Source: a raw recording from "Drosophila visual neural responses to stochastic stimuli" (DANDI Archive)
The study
The authors altered single cell types in the fly motion-detection circuit, mainly through ion channel expression, and imaged the direction-selective T4 (light edges) and T5 (dark edges) cells to ask how input timing relates to speed tuning. T4 receives excitation from Mi1 and Tm3 and inhibition from Mi4 and the amacrine cell CT1.

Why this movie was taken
It is one of many recordings across genotypes and controls, not chosen for what it shows. In this living female fly, tetanus toxin blocks synaptic output of CT1. T4 and T5 express GCaMP6f (brighter when calcium rises), imaged in the optic lobe by two-photon at 930 nm. Left: fluorescence, fixed contrast. Right: dF/F against each pixel's 25th percentile in the clip, -26.7% (black) to +222.1% (white). The clip is raw frames 1-780 of 12762, four averaged per frame (about 0.31 s), 0-59.69 s if the stated 13 Hz is right (a series header says 3 Hz). Frames appear already motion-corrected; black margins and jumps may remain. Bleaching is uncorrected. Horizontal stripes or uniform flicker are probably stray stimulus light. Visual stimuli were used in the session, but their content and times here are not stored. Scale is not recorded; the view may be rotated or mirrored.

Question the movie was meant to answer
How do T4 and T5 calcium signals behave during visual stimulation when CT1 output is blocked?

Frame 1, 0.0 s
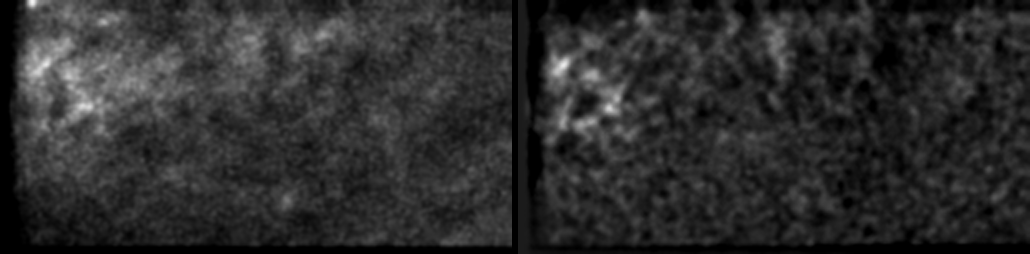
T4 and T5 neurons are the first strongly direction-selective cells in the fly's motion pathway. From other work, T4 dendrites sample neighbouring columns in the medulla and T5 dendrites do so in the lobula, and both send axons to four lobula plate layers, one per preferred direction. T4 compares excitation from Mi1 and Tm3 with offset inhibition from Mi4 and CT1, and CT1 also contacts T5. CT1 is a single giant GABAergic amacrine cell per optic lobe whose terminals work almost independently, column by column. Here tetanus toxin cleaves its synaptobrevin, so CT1 should still receive input but release little transmitter. The question is how T4 and T5 calcium behaves without that inhibition.

At the opening, a cluster of T4/T5 processes at one edge of the imaged neuropil already holds calcium above its own low reference level: GCaMP6f is bright there and dF/F is raised in small patches and short strands around dark gaps. These are probably neurites or terminals of several cells; the gaps may be unlabelled profiles or quiet processes. A fainter strand is raised farther along the same margin, while most remaining tissue is near baseline, within noise. One frame cannot separate a visual response from spontaneous activity, or from early brightness before bleaching.

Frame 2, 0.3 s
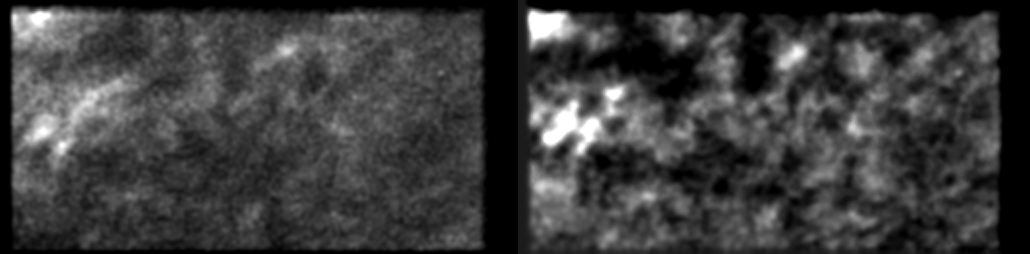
The T4/T5 processes brighten broadly over this interval, but the strong local dF/F patches are not local calcium events. The same bright strands, the small bright spot and the very bright profile at the tissue margin all reappear displaced together, in the same direction and by a similar amount. Active neurites would brighten in place, and not all shift at once. The tissue moved, or the motion correction jumped, since the empty margins moved too.

The strong dF/F patches therefore mostly show bright neurites lying over pixels whose reference was set by dimmer tissue, next to dark zones they vacated. The saturated corner is the margin profile brought further into view, not a neuron switching on.

Allowing for that displacement, the neuropil as a whole is still about a quarter brighter than at the opening. Many T4/T5 processes may be gaining calcium together, perhaps as the screen or scanning light comes on; other flies in the study also brighten, mostly less, at their start. A shift in depth could do the same, so nothing here can be assigned to the loss of CT1 inhibition.

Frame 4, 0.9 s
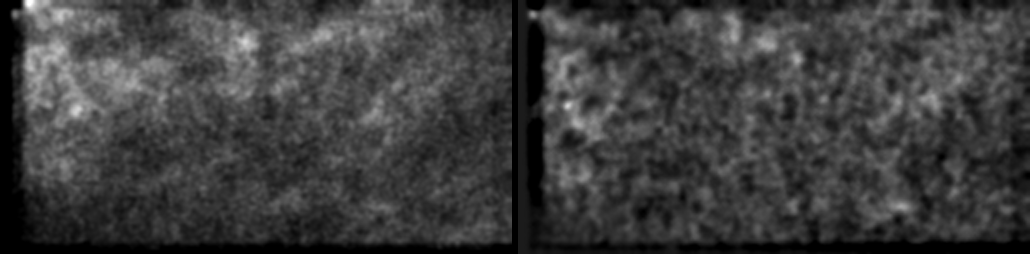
The T4/T5 population is still broadly bright, about 40% above its low reference, although the strongest local patches were false. Those patches persisted through about 0.6 s, then collapsed across the whole cluster in a single step as the same neurites and the empty margins jumped back together. Calcium clearance would dim processes in place, so this supports the reading that the patches came from misplaced tissue. The neurites are now within a small shift of their usual position, making dF/F more trustworthy here.

The diffuse elevation survives that realignment. It peaked near 0.6 s, at about half above reference, and has begun to fall across nearly the whole neuropil. A shared calcium rise after the light comes on would look like this, and bleaching alone would not, because the brightness rose first. A depth shift remains possible, since the brightest strands also look more diffuse. Without a stimulus record, this cannot be attributed to CT1 block.

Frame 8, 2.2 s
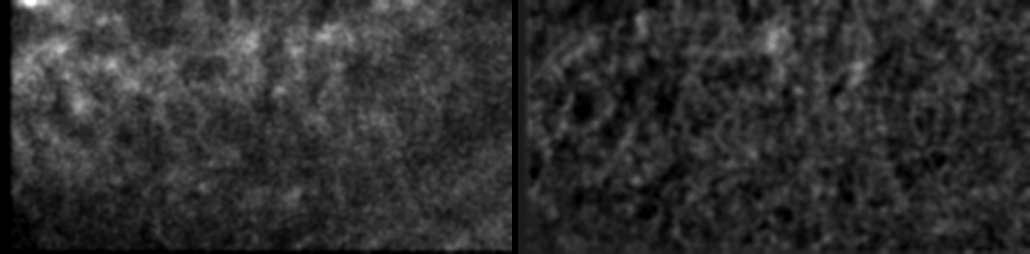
The T4/T5 population settles from a broad elevation toward its low reference level: the whole neuropil falls from about 40% above reference at 0.9 s to about 10% at 2.2 s. The tissue is nearly in register throughout, so this smooth decline is not the displacement seen earlier. It fits calcium being cleared after a shared, transient drive at the start of the recording, though slow settling in depth could also dim the whole field. The neurites sharpen at 1.2 s, which shows that focus did change.

Two small T4/T5 profiles deeper along the upper neuropil stand out at 1.2 s, then weaken in place while remaining slightly raised at 2.2 s. That fits a brief calcium rise in single neurites or terminals, but their onset coincides with the refocusing, so movement could also explain it.

A round patch in the margin cluster now sits below reference, either a quieter process or slight misalignment. The early elevation is not sustained, so CT1 block alone does not hold T4/T5 calcium high here.

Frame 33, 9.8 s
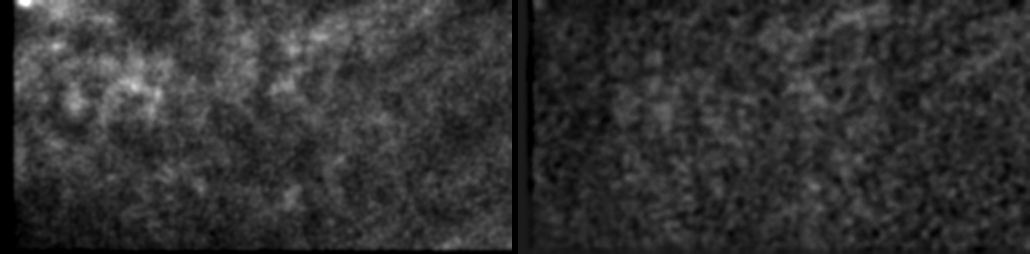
The T4/T5 population stays near its reference calcium level until about 7.4 s, then brightens broadly. The two profiles deeper in the upper neuropil fade unevenly toward the noise by about 7 s.

At 7.7 s much of the neuropil rises within one frame to about 15-20% above reference, most strongly in the margin cluster, where a small profile brightens sharply. The rise subsides unevenly, and a weaker elevation is present again at 9.8 s over the inner margin cluster and upper neuropil. Brighter tissue gains more and the tissue-poor corner very little, so stray stimulus light is a poor explanation. A weak, shared calcium rise in many T4/T5 processes is possible. The tissue also shifts slightly at 7.7 s and sharpens by 8.6 s, so a change of depth is an equal rival.

The round patch below reference in the margin cluster returns near 7.4 s, when the border is back near its 2.2 s position, and vanishes with a later jump. It follows position, so misalignment explains it better than a quieter process. Nothing here shows strong, sustained excitation without CT1 output.

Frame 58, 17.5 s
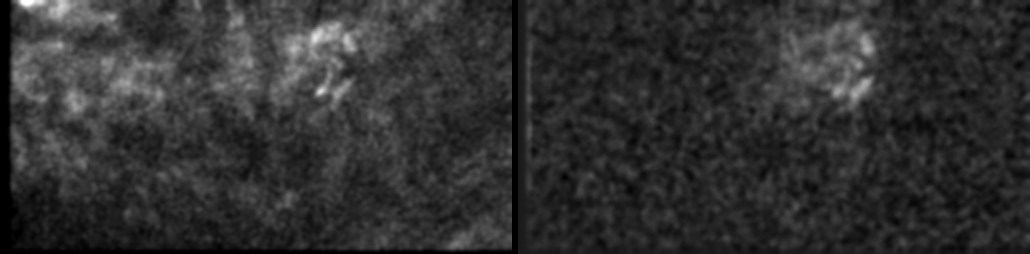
A compact group of T4/T5 processes in the upper neuropil, deeper than the margin cluster, now shows the clearest calcium rise so far. By 17.5 s several short, elongated profiles are bright in both GCaMP6f and dF/F, including two parallel ones and an arc above them, with softer elevation beside them toward the margin cluster. The parallel pair nearly doubles in about 0.3 s. Surrounding tissue barely moves and no vacated dark zones appear, so displacement is a poor explanation. The profiles are probably T4/T5 neurites or terminals sharing local input.

The population was not quiet before this. A soft patch low in the margin-side half rises near 12.6 s, within the 10-13.5 s in which several other flies on the same protocol, including controls, show activity sweeping across T4/T5, so it may be a weak visual response. At 14.2 and 16.3 s most of the neuropil brightens together by about a quarter and then fades, with a small far-end profile standing out at 16.3 s. These broad steps could be shared drive or brain movement in depth.

Without CT1 output, T4/T5 can evidently still produce brief, spatially confined calcium signals. The other flies examined are mostly quiet at 17.5 s, so visual drive of this event is uncertain.

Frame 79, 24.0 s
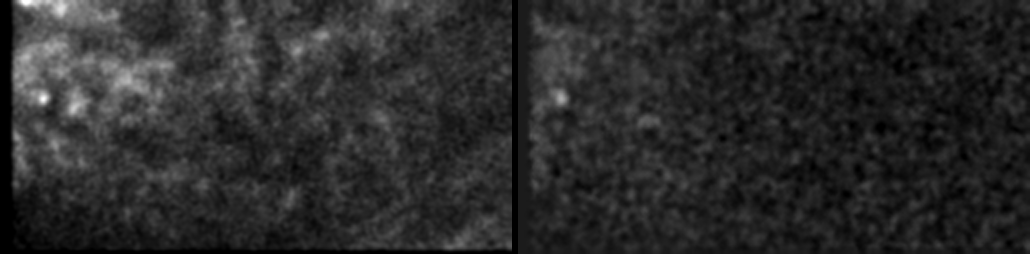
The same compact group of T4/T5 processes in the upper neuropil fires two calcium transients, which strengthens the case that the 17.5 s rise was real activity. The first peaks at 17.8 s, with the two parallel profiles at more than twice their reference brightness, and fades over about a second. The whole neuropil is briefly brighter at 18.2 s, and a soft neighbouring patch glows at 18.8 s. The group is then quiet until 21.2 s.

At 21.5 s the parallel profiles and the arc above them begin to rise again, peaking at 21.8 s at about the same size, joined by short profiles along the upper border and weaker ones toward the far end. Nearby structures hold position, and the outlines match the first event, so the same neurites or terminals were probably driven twice. By 22.8 s only weak elevation remains. A small profile in the margin cluster rises at 22.5 s and again, more strongly, by 24.0 s amid soft elevation.

The later activity overlaps the period, from about 22 to 25.5 s, when T4/T5 in several other flies, controls included, respond in sweeps. A moving pattern is therefore plausible for the second event but not shown. Calcium falls within about a second despite CT1 block, so CT1 release is not needed to end these events.

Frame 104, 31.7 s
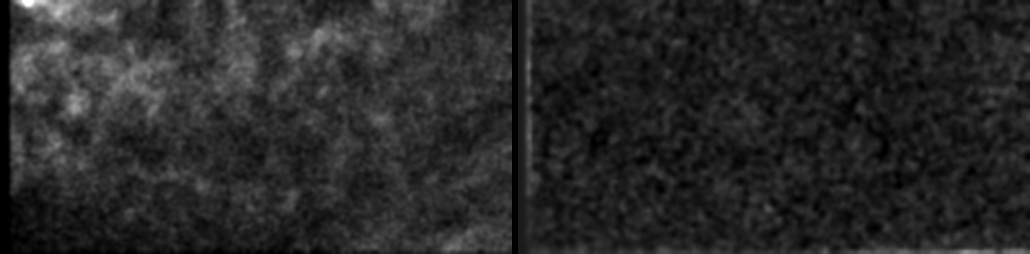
T4/T5 processes at separate sites take turns producing brief calcium transients, and the population is then quiet again. The small profile active in the margin cluster at 24.0 s is no longer raised at 25.2 s, when a neighbouring patch around a dark gap brightens. This activity moves to the inner end of the cluster by 25.5 s, weakens at 26.5 s, rises again with nearby short strands at 27.7 s, and has largely faded by 29.2 s. Its GCaMP6f brightness rises and falls nearly in place, so repeated calcium entry into the same few neurites is likelier than movement. At 28.6 s a weaker brightening, about 15%, covers much of the neuropil for a frame or two, from shared drive or a change in depth.

Oblique fibres at the far lower corner are weakly raised from 25.2 to 27.1 s, possibly axons, although a depth change could do this. By 30.2 s a compact pair of profiles at the far upper end is clearly bright; it is already dimmer at 30.5 s and gone by 31.7 s.

Local inputs from a changing stimulus would explain the sequence, as would spontaneous activity. Even with CT1 output blocked, the signals do not accumulate between events.

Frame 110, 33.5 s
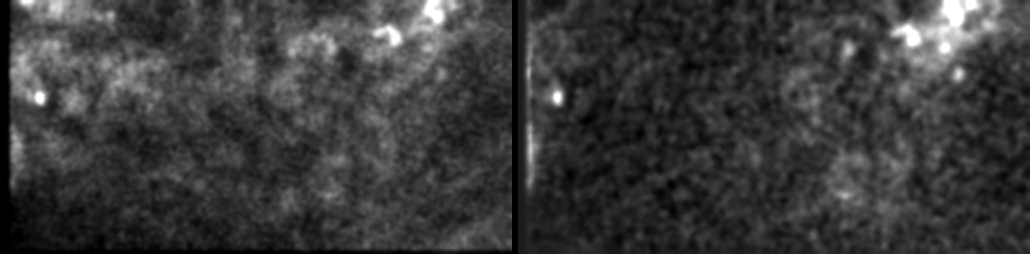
Two distant groups of T4/T5 processes switch on almost together, giving the strongest calcium transient so far. The population is quiet until 32.9 s. At 33.2 s one small profile in the margin cluster begins to rise and the far upper end lifts. By 33.5 s that profile is intense, and several profiles at the far upper end, the region active at 30.2-30.5 s, are bright in GCaMP6f, with dF/F saturated in places. A softer elevation covers most of the deeper and far neuropil, including sites well below.

The borders shift slightly, which could explain the bright edge strip. It cannot easily explain the new compact profiles, which had no bright counterpart nearby. Most of the rise takes about 0.3 s, fast enough for synaptic drive followed by calcium entry.

Several other flies on the same protocol, both controls and CT1-blocked, begin a sweep of T4/T5 activity within about half a second of this time in their recordings. A shared visual event is therefore the likeliest cause, probably an edge reaching this part of the retinotopic map. The same timing occurs with CT1 intact, so the event itself is not a product of CT1 loss, and its amplitude cannot be credited to that loss.

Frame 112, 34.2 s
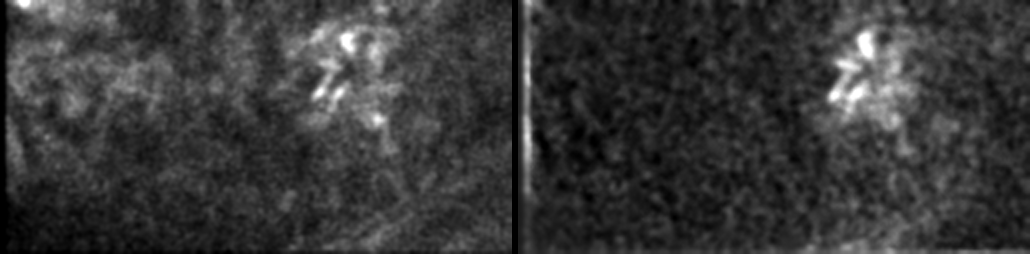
A neighbouring group of T4/T5 processes fires as the far-end group fades, so activity hands over between patches. By 33.8 s the far-end region has lost more than half its signal, and by 34.2 s it is nearly back to reference; the margin profile dims in place and is gone by 34.2 s. Meanwhile, a profile beside a dark gap in the deeper upper neuropil, already raised at 33.5 s, strengthens. At 34.2 s the two parallel, elongated profiles seen at 17.8 and 21.8 s brighten beside it, within a softer halo, to nearly three times their reference brightness.

Their reappearance with matching outlines suggests the same T4/T5 neurites or terminals were driven again. A stepwise handover between neighbouring sites fits an edge crossing the retinotopic map, and sweeps of T4/T5 activity are in progress in other flies at this point of the protocol. The tissue shifts slightly, which may explain the edge strip and lower fibres, but not these new profiles.

Loss over about 0.3-0.6 s is plausible for GCaMP6f once drive ends, though refocusing may contribute and the 3 Hz header would stretch all these times. Either way, these signals still end without CT1 output.

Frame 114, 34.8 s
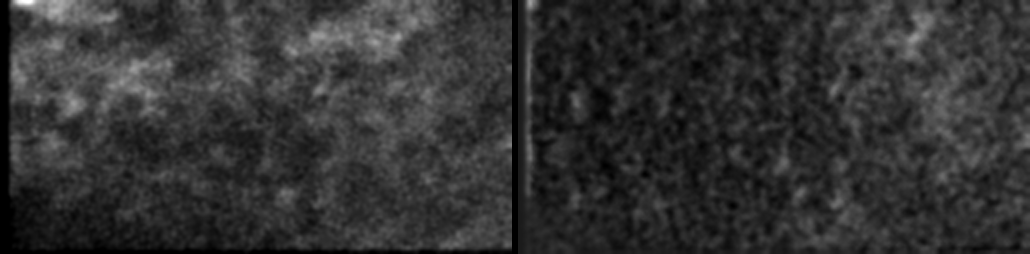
The T4/T5 group that took over at 34.2 s now loses its calcium signal, and no neighbouring patch clearly takes its place. At 34.5 s the same parallel profiles and the profile beside the dark gap hold their positions and outlines but have dimmed to about half, while the soft halo and weaker neurites around them have nearly returned to reference. Dimming in place fits falling drive with calcium being cleared, and such a drop in 0.3 s is plausible for GCaMP6f.

The final step, at 34.8 s, is less trustworthy: the tissue jumps and its texture blurs, so a focal shift probably removed some remaining signal. The oblique lower fibres lose their elevation at this same jump, favouring a positional or depth artefact over axonal activity. The faint lift toward the far end may have the same cause.

Without CT1 output, this strong event still begins to decay promptly. In two control flies, strong local signals typically halve over about 0.3-0.6 s, so nothing here suggests slower decay, though motion and coarse timing limit the comparison.

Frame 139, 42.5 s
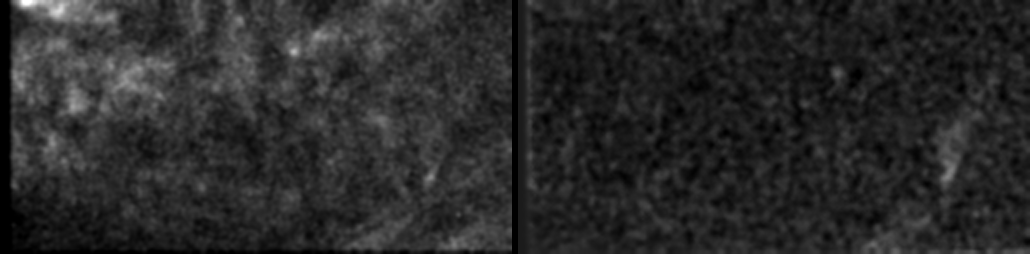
The T4/T5 population flickers for several seconds, with one clear local transient inside activity that otherwise looks partly like changes of depth. At 35.1 s a strand in the far upper neuropil brightens as the whole field lifts. From 36.0 to 40.6 s, neurites around a dark gap in the upper neuropil and a short profile at the inner end of the margin cluster rise and fall repeatedly, mostly in the frames when the whole neuropil brightens by 15-20%. That shared timing, and paired bright and dark patches in the margin cluster at 38.8 s, favour depth and position changes, though some sustained calcium is possible.

The exception is at 37.5 s, when the two parallel profiles seen at 17.8, 21.8 and 34.2 s light up again in the same place and shape, more weakly, and fade by 38.5 s. Their rise is much larger than the small change around them, so the same T4/T5 neurites probably took up calcium again.

The short profile has faded by 40.3 s, and the upper elevation by 41.5 s. At 42.5 s an elongated profile low at the far end brightens, perhaps a neurite or axon, as the neighbouring oblique fibres sharpen, so refocusing could have revealed it. No sustained, population-wide activity follows without CT1 output.

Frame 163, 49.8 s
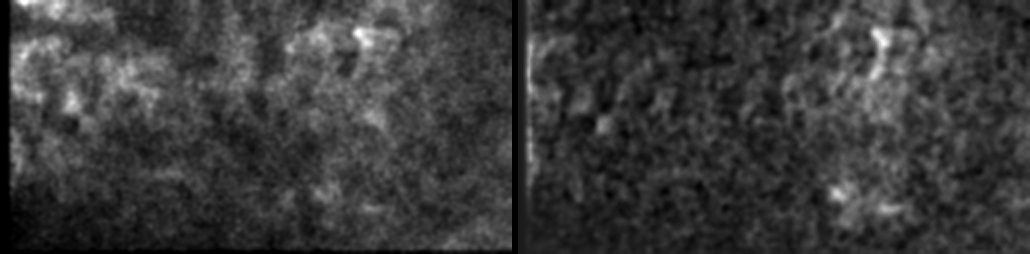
T4/T5 processes produce two successive strong transients in the upper neuropil, first in a familiar group and then in a neighbour. Before that, activity is sparse: at 42.8-43.1 s a compact profile lower in the neuropil nearly doubles its brightness and fades, a small margin-cluster profile is raised at 43.7 s, and a weak brightening centred on the margin cluster comes and goes at 45.8 s. At 47.4 s an upper strand and a small site well below it lift faintly.

At 48.9-49.2 s the two parallel profiles and the arc above them fire together, nearly doubling in the same place and shape as in four earlier events, then fall sharply by 49.5 s. Such repeatable outlines point to the same T4/T5 neurites or terminals being driven again.

At 49.8 s a curved neurite beside the dark gap becomes intense, within a soft halo, and two compact profiles well below it brighten. The whole neuropil also rises by about a quarter and displaced pairs appear in the margin cluster, so refocusing adds to this step, but the two sites gain far more than their surroundings. Their rough alignment could mean shared retinotopic input to different layers, perhaps dendrites and terminals, though this is a guess. Two control flies are quiet by 49 s, so visual drive is uncertain here.

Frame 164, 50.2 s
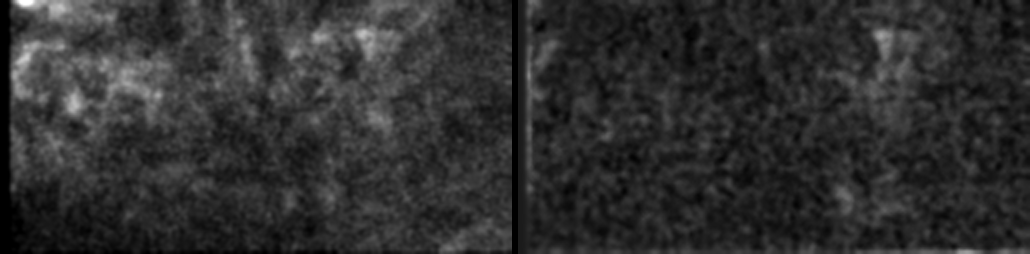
The T4/T5 processes at both levels lose much of their calcium signal together, so the 49.8 s event is already declining or has partly slipped out of focus. The upper neurite falls by nearly half but stays clearly raised, especially at its tip, within a weakened halo, while the two compact profiles below it fade to faint traces. Falling together, after having been active together, fits one shared, brief input to both sites, with calcium then being cleared.

Movement is mixed in, however. The broad brightening of the whole neuropil drops away in the same step. The continuous curved neurite is replaced by a wedge with two short, weaker profiles beneath it, and the light and dark pair in the margin cluster vanishes as the borders shift. Clearance alone should dim a neurite without redrawing its outline, so a position or depth change probably contributed, and this drop is a poor measure of decay speed. No neighbouring patch takes over, and the signal left in the upper neurite shows that the event is not yet finished.

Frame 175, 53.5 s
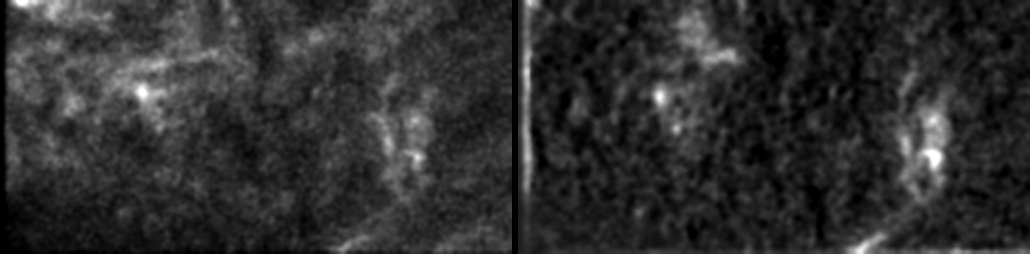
T4/T5 calcium activity passes from the upper neurite to new sites lower in the neuropil, then strengthens toward the far end. The upper neurite reappears as a continuous thin strand and stays raised by more than half until 51.7 s, a longer signal than most here, to which a depth change may contribute. As it fades at 52.0 s, a compact profile below it brightens, the site that was active at 42.8 s. It peaks at 52.6 s at about two and a half times its reference. At 52.9 s it dims in place while a second profile, farther along, lights up. By 53.5 s the first is nearly quiet; the second remains bright at nearly the same site, joined by elongated profiles around dark gaps, while a margin-cluster profile also brightens.

This staggered recruitment could reflect a stimulus crossing neighbouring retinotopic inputs. Two control flies on the same protocol are quiet throughout this period, however, so spontaneous or movement-related activity is at least as plausible.

The final step also involves movement or refocusing: the oblique lower fibre and edge strip shift, so the margin profile, upper strands and some added profiles may merely have come into view. Without CT1 output, the clearest signals remain local and sequential.

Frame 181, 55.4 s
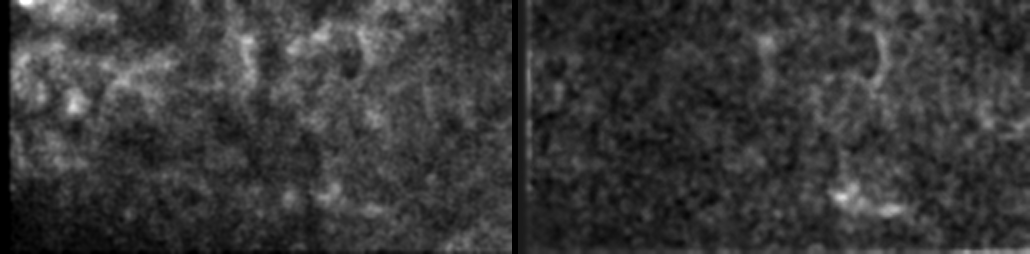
The far-end T4/T5 group completes a local calcium transient as strong as the 33.5 s event, then falls silent as activity appears at another site. At 53.8 s its elongated profiles saturate dF/F and a thin strand running from them brightens, perhaps a connected neurite. By 54.2 s the same outlines have dimmed in place to about half, so falling drive and calcium clearance are likely. The further collapse by 54.5 s comes as the oblique fibre also vanishes, so refocusing may exaggerate it.

The margin profile and upper strand do not share this peak; they decline slowly from 53.5 s and fade along with the edge strip, suggesting displacement contributed there while the far-end peak itself was real.

A lower profile, faint from 54.5 s, strengthens by 55.4 s with a neighbour. In that same frame the whole neuropil brightens by about a quarter and a curved upper neurite appears, as tissue texture sharpens. This is among the broadest rises of the clip. Shared drive of many T4/T5 processes is possible, but a depth change is an equal rival. Without CT1 output, even the saturating local event ends promptly.

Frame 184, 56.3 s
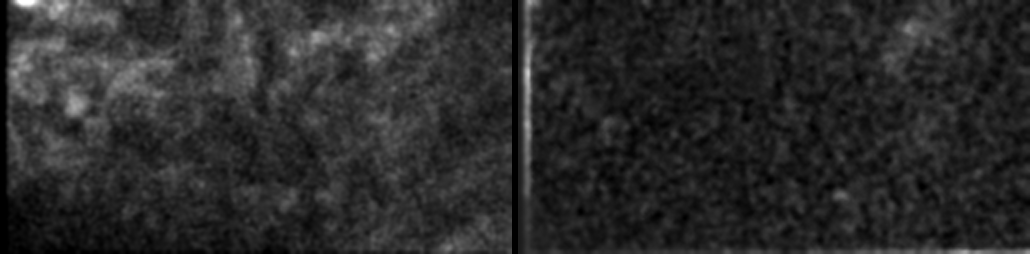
T4/T5 signals decline across the whole neuropil over about 0.9 s, and the population returns close to reference. The general brightening falls stepwise from about a quarter above reference at 55.4 s to none at 56.3 s. The lower pair fades within it: both profiles dim nearly in place at 55.7 s, and by 56.0 s the neighbour has almost gone while the main profile shrinks to a compact spot, only faint at 56.3 s. The graded time course fits ending input followed by calcium clearance and GCaMP6f unbinding, but a field-wide return in depth would carry the local pair down with it, so the fade is not a clean measure of decay in these neurites.

The curved upper neurite and the strand nearer the margin cluster instead hold until 55.7 s, then lose their outlines as the edge strip brightens and their GCaMP6f texture blurs. That favours a depth change over a calcium transient. Short profiles appearing at the far upper end at 56.0 s, and a small oblique one in the margin cluster, could be brief activity or newly exposed neurites. Only weak far-end elevation remains, so again no sustained activity follows without CT1 output.

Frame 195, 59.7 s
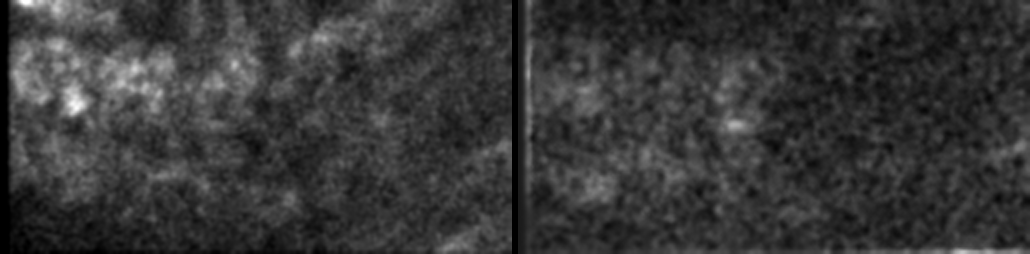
T4/T5 processes in the margin-side half of the neuropil brighten together after about two nearly quiet seconds, a regional calcium response. The population is near reference from 56.9 to 57.8 s, apart from one brief small profile low in the far half at 57.2 s. A compact patch well below the margin cluster rises first, at 58.2 s, and nearly doubles by 59.1 s. By then the margin cluster and profiles deeper in the upper neuropil have joined it in GCaMP6f and dF/F, with a dimmer zone between the two levels. By 59.7 s the lower patch has softened, though it and the deeper profile remain raised.

The active region ends sharply partway along the neuropil while the far half stays quiet, as expected if a stimulus covers only part of the retinotopic map. Several other flies on the same protocol, including controls, also begin responding between about 58 and 60 s, so visual drive is likely. The sharpened texture and a newly visible oblique fibre at 59.1 s show that a depth change may add to the breadth.

The clip ends before full decay. Because flies with intact CT1 also respond at this time, the response itself does not indicate lost inhibition.

